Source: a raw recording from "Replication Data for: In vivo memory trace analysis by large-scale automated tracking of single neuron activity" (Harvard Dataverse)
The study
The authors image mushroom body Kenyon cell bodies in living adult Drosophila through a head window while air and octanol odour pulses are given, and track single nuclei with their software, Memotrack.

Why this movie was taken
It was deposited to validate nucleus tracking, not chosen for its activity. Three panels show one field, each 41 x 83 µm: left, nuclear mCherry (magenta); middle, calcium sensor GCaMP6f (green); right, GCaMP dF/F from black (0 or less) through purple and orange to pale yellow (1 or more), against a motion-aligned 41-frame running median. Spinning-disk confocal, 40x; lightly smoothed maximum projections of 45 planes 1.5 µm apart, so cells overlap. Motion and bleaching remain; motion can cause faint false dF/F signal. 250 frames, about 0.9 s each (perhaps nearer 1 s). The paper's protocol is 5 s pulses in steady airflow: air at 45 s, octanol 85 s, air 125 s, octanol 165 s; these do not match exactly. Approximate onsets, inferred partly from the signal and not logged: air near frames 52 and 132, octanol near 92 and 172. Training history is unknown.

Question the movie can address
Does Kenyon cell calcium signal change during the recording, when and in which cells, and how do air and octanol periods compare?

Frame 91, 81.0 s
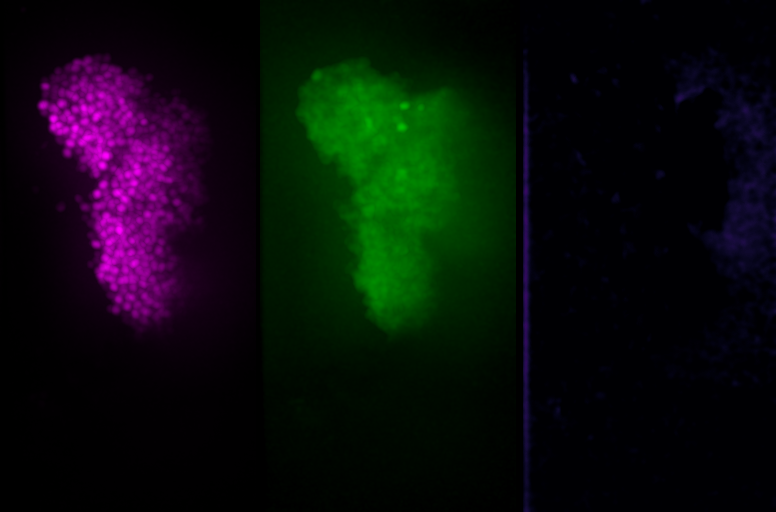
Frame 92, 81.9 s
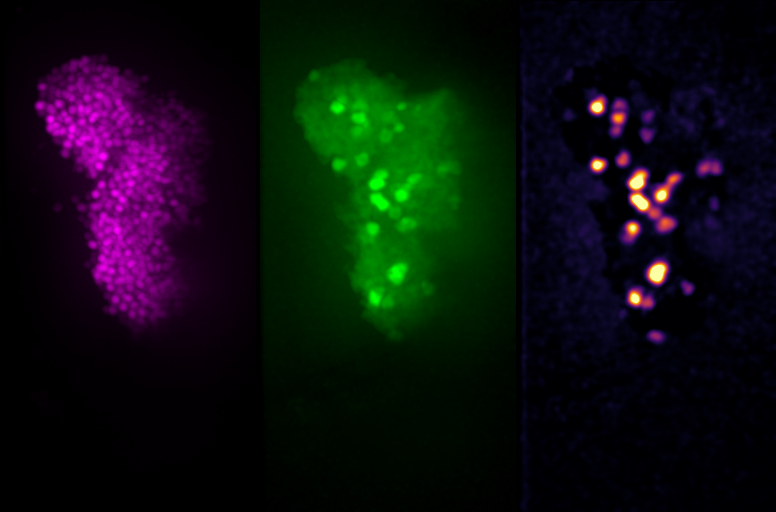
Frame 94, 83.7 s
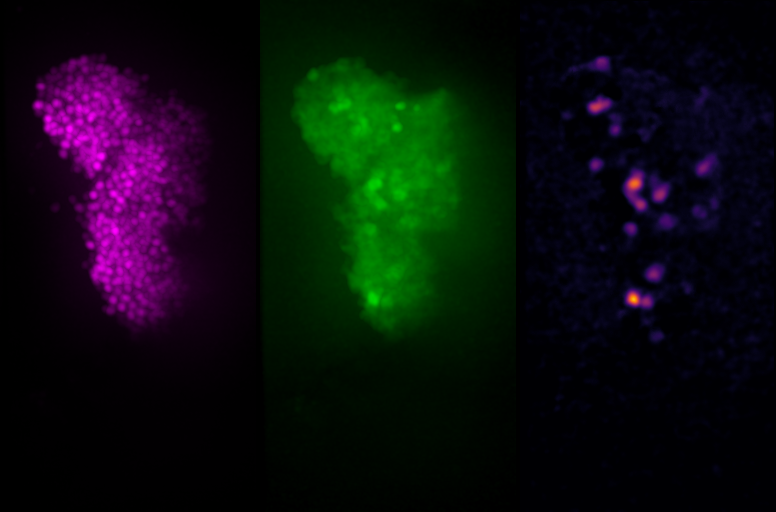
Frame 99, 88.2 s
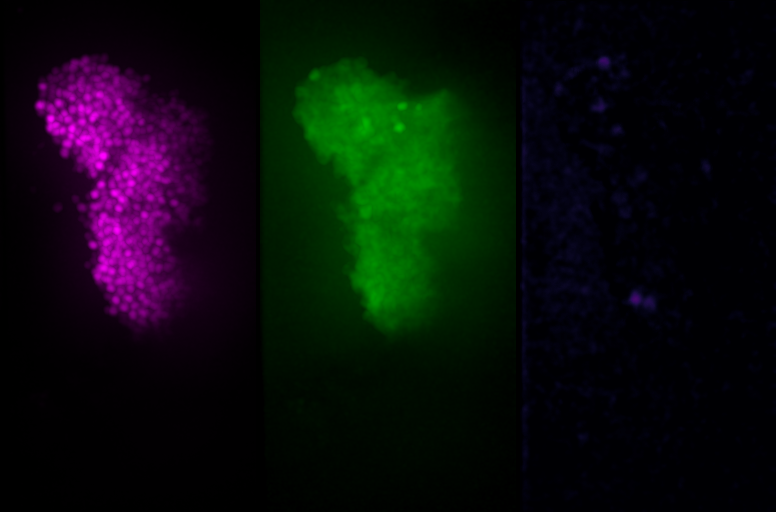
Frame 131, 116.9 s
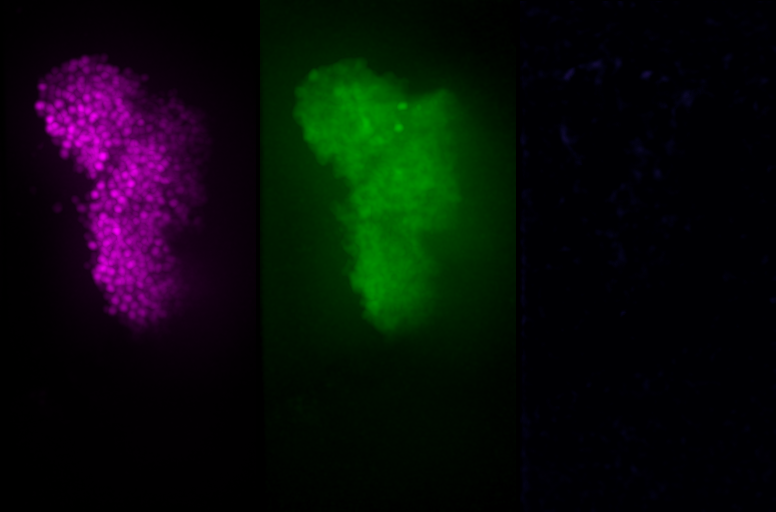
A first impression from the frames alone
Diffuse calcium rise beside the cluster leads each octanol burst by one frame. Seen: a broad dF/F haze appears at 81.0 s (weak) and 152.9 s (stronger), each one frame before scattered somata fire, and weakens as they light up. Haze at other times (38.7, 127.7, 171.8, 191.6, 204.2 s) follows brain slides and precedes no burst. The notes found that these two exceed what movement produces, and that the brain in nearly the same position at 171.8 s gave less than a third of the haze. Established: projection neurons contact Kenyon cell dendrites in the calyx, and soma calcium lags. Inference: this could be calyx calcium, giving an input readout in a recording made for soma tracking. Since no soma lit up in the haze frames, a pure plane-order explanation requires all responders to lie in planes imaged before the odour arrived. No comparable haze precedes the air rises, but one scaled to those weak responses might be undetectable.

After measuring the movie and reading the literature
Glow beside cells brightens before odour response
In one fly brain scanned slice by slice, a diffuse calcium glow beside the memory-centre cells brightened one scan before nearly all responding cell bodies at both octanol responses, and the slice order, which is unknown, could by itself produce that lead.

The decisive test could not be run. Whether the glow truly leads the cell bodies depends on when each plane was taken, and neither the raw stacks, the scan direction nor the valve times are available. What follows separates what is seen from what remains untested.

Kenyon cells have dendrites in the calyx beside their cell bodies, and both compartments respond to odour (PMC5960692). A glow at odour is therefore expected; its early arrival is the point of interest.

Seen: in 2 of 2 octanol responses, in one fly, the right flank brightens at frames 91 and 171, one frame before the burst in the cell bodies. Raw, frame 91 is hardly above movement (0.11 against 0.10). After brain position and the nuclear channel are regressed out, the two leads are 0.213 and 0.199, 16-17 SD, the largest values in the movie; 0 of 198 non-stimulus frames exceed 0.1. The nuclear channel has no matching rise, and blocked cross-validation agrees. 'Weak, then stronger' was movement. The two air pulses show no detectable lead, but a proportionate one would be near the noise.

Of 25 cell-body peaks responding at both bursts, 22 are flat in the lead frames; of 17 strong ones, none lead. The three that lead all border the haze. One, near (200,123), is a compact spot about the size of a soma. It exceeds what a simulated projection edge produces, though its peak moves 1.3 um between responses; a second spot did not survive that simulation. So at most one cell body visibly starts with the haze.

Preferred reading, inferred: light from Kenyon cell neuropil, sampled late in the 45-plane, 0.9 s sweep, after the odour arrived and after most soma planes. A maximum projection cannot make the brightening, but it can make this order. The bursts are 80 frames apart and the protocol onsets 80 s apart, so with volumes of about 1 s the second response repeats the first one's sampling phase and adds little to the timing argument.

Evidence against that reading: it requires 22 of 25 responders, including 7 of 10 among dim and perhaps deep nuclei, to have been scanned before the haze plane. The haze also falls faster than the somata, to 0.20 and 0.27 of peak after two frames against 0.36 and 0.35, with an error of about 0.06. I therefore leave about 13% for a true lead.

The passages read in the source paper do not report the glow. In this recording, frame order should not be read as time order between depths until the raw stacks are checked.

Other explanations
1. A true calyx-before-soma delay of a substantial fraction of a second, about 13%. For: 2 of 2 responses; 22 of 25 responders flat in the lead frames; haze decays faster than somata. Against: no plane times; phase possibly repeated; one candidate co-starting spot.

2. Deep or out-of-field Kenyon cell somata seen as blur instead of calyx (a rival on source, compatible with plane order), about 25%. For: the compact spot. Against: the haze is smooth and far broader than the spot.

3. Movement or focus artefact, about 3%. For: raw haze follows position, and frames 44, 142, 192 and 214 show it. Against: over 7 cross-validated SD, no red residual, and position-matched controls still leave about 20-25% dF/F.

4. Light scattered from visible somata, about 3% for the lead. For: other flanks glow at 92 and 172. Against: visible somata are flat while the right flank peaks. It probably adds to the haze from 92 and 172, which also blurs the decay comparison.

5. Corrupted stacks, reported by the paper at random times, about 1%. Against: exactly 80 frames apart, mCherry intact (correlation 0.998 and 0.995).

6. Display or baseline artefact, about 1%: reproduced from the GCaMP panel with own registration and baseline.

PROJECTION: the maximum projection of sequential planes cannot create the brightening, but can create its frame order relative to somata, hides any haze beneath the bright cluster, and sharpens the haze edge.

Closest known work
Nearest: PMC5960692 (opened): odour-evoked calcium in Kenyon cell dendrites (calyx) and somata at 5 Hz, mostly 'on' responses in both. Same: both compartments respond, so a calyx glow at odour is expected. Different: about post-odour patterns; no onset-lag measure in the passages read.

PMC7188892 (source, opened): same preparation and protocol, soma responses to octanol; no flank haze or lead found.

PMC8741211 (opened by keyword): octanol and other odours in projection neuron boutons and Kenyon cell dendrites in the calyx. Same: octanol drives calyx calcium. Different: no soma-to-calyx timing found.

PMC7541083 (opened by keyword): about 5 Hz volumetric imaging, stated too slow to show propagation along APL neurites. Same: a timing limit. Different: about APL inhibition.

LEFT AS NEW: only that this soma-tracking recording carries an odour-locked flank glow appearing one frame early. Searches on neuropil contamination and slice timing gave no closer match.

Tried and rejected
- Second compact spot near (210,146): withdrawn; a simulated projection edge reaches the same contrast.
- Two of the three 'leading' peaks, (199,222) and (181,248), border the notch haze with lead z 3.7-5.9, within the general edge range; not counted as somata.
- Claim that the haze copies the soma time course one frame early: narrowed; it falls faster at two frames.
- Soma decay ratio as depth or timing proxy: no relation to x or mCherry (rho -0.15 to 0.21, p at least 0.26).
- Air pulses as a test of the lead: below detection.
- Red bleed or focus and scattered soma light as cause of the lead: rejected.

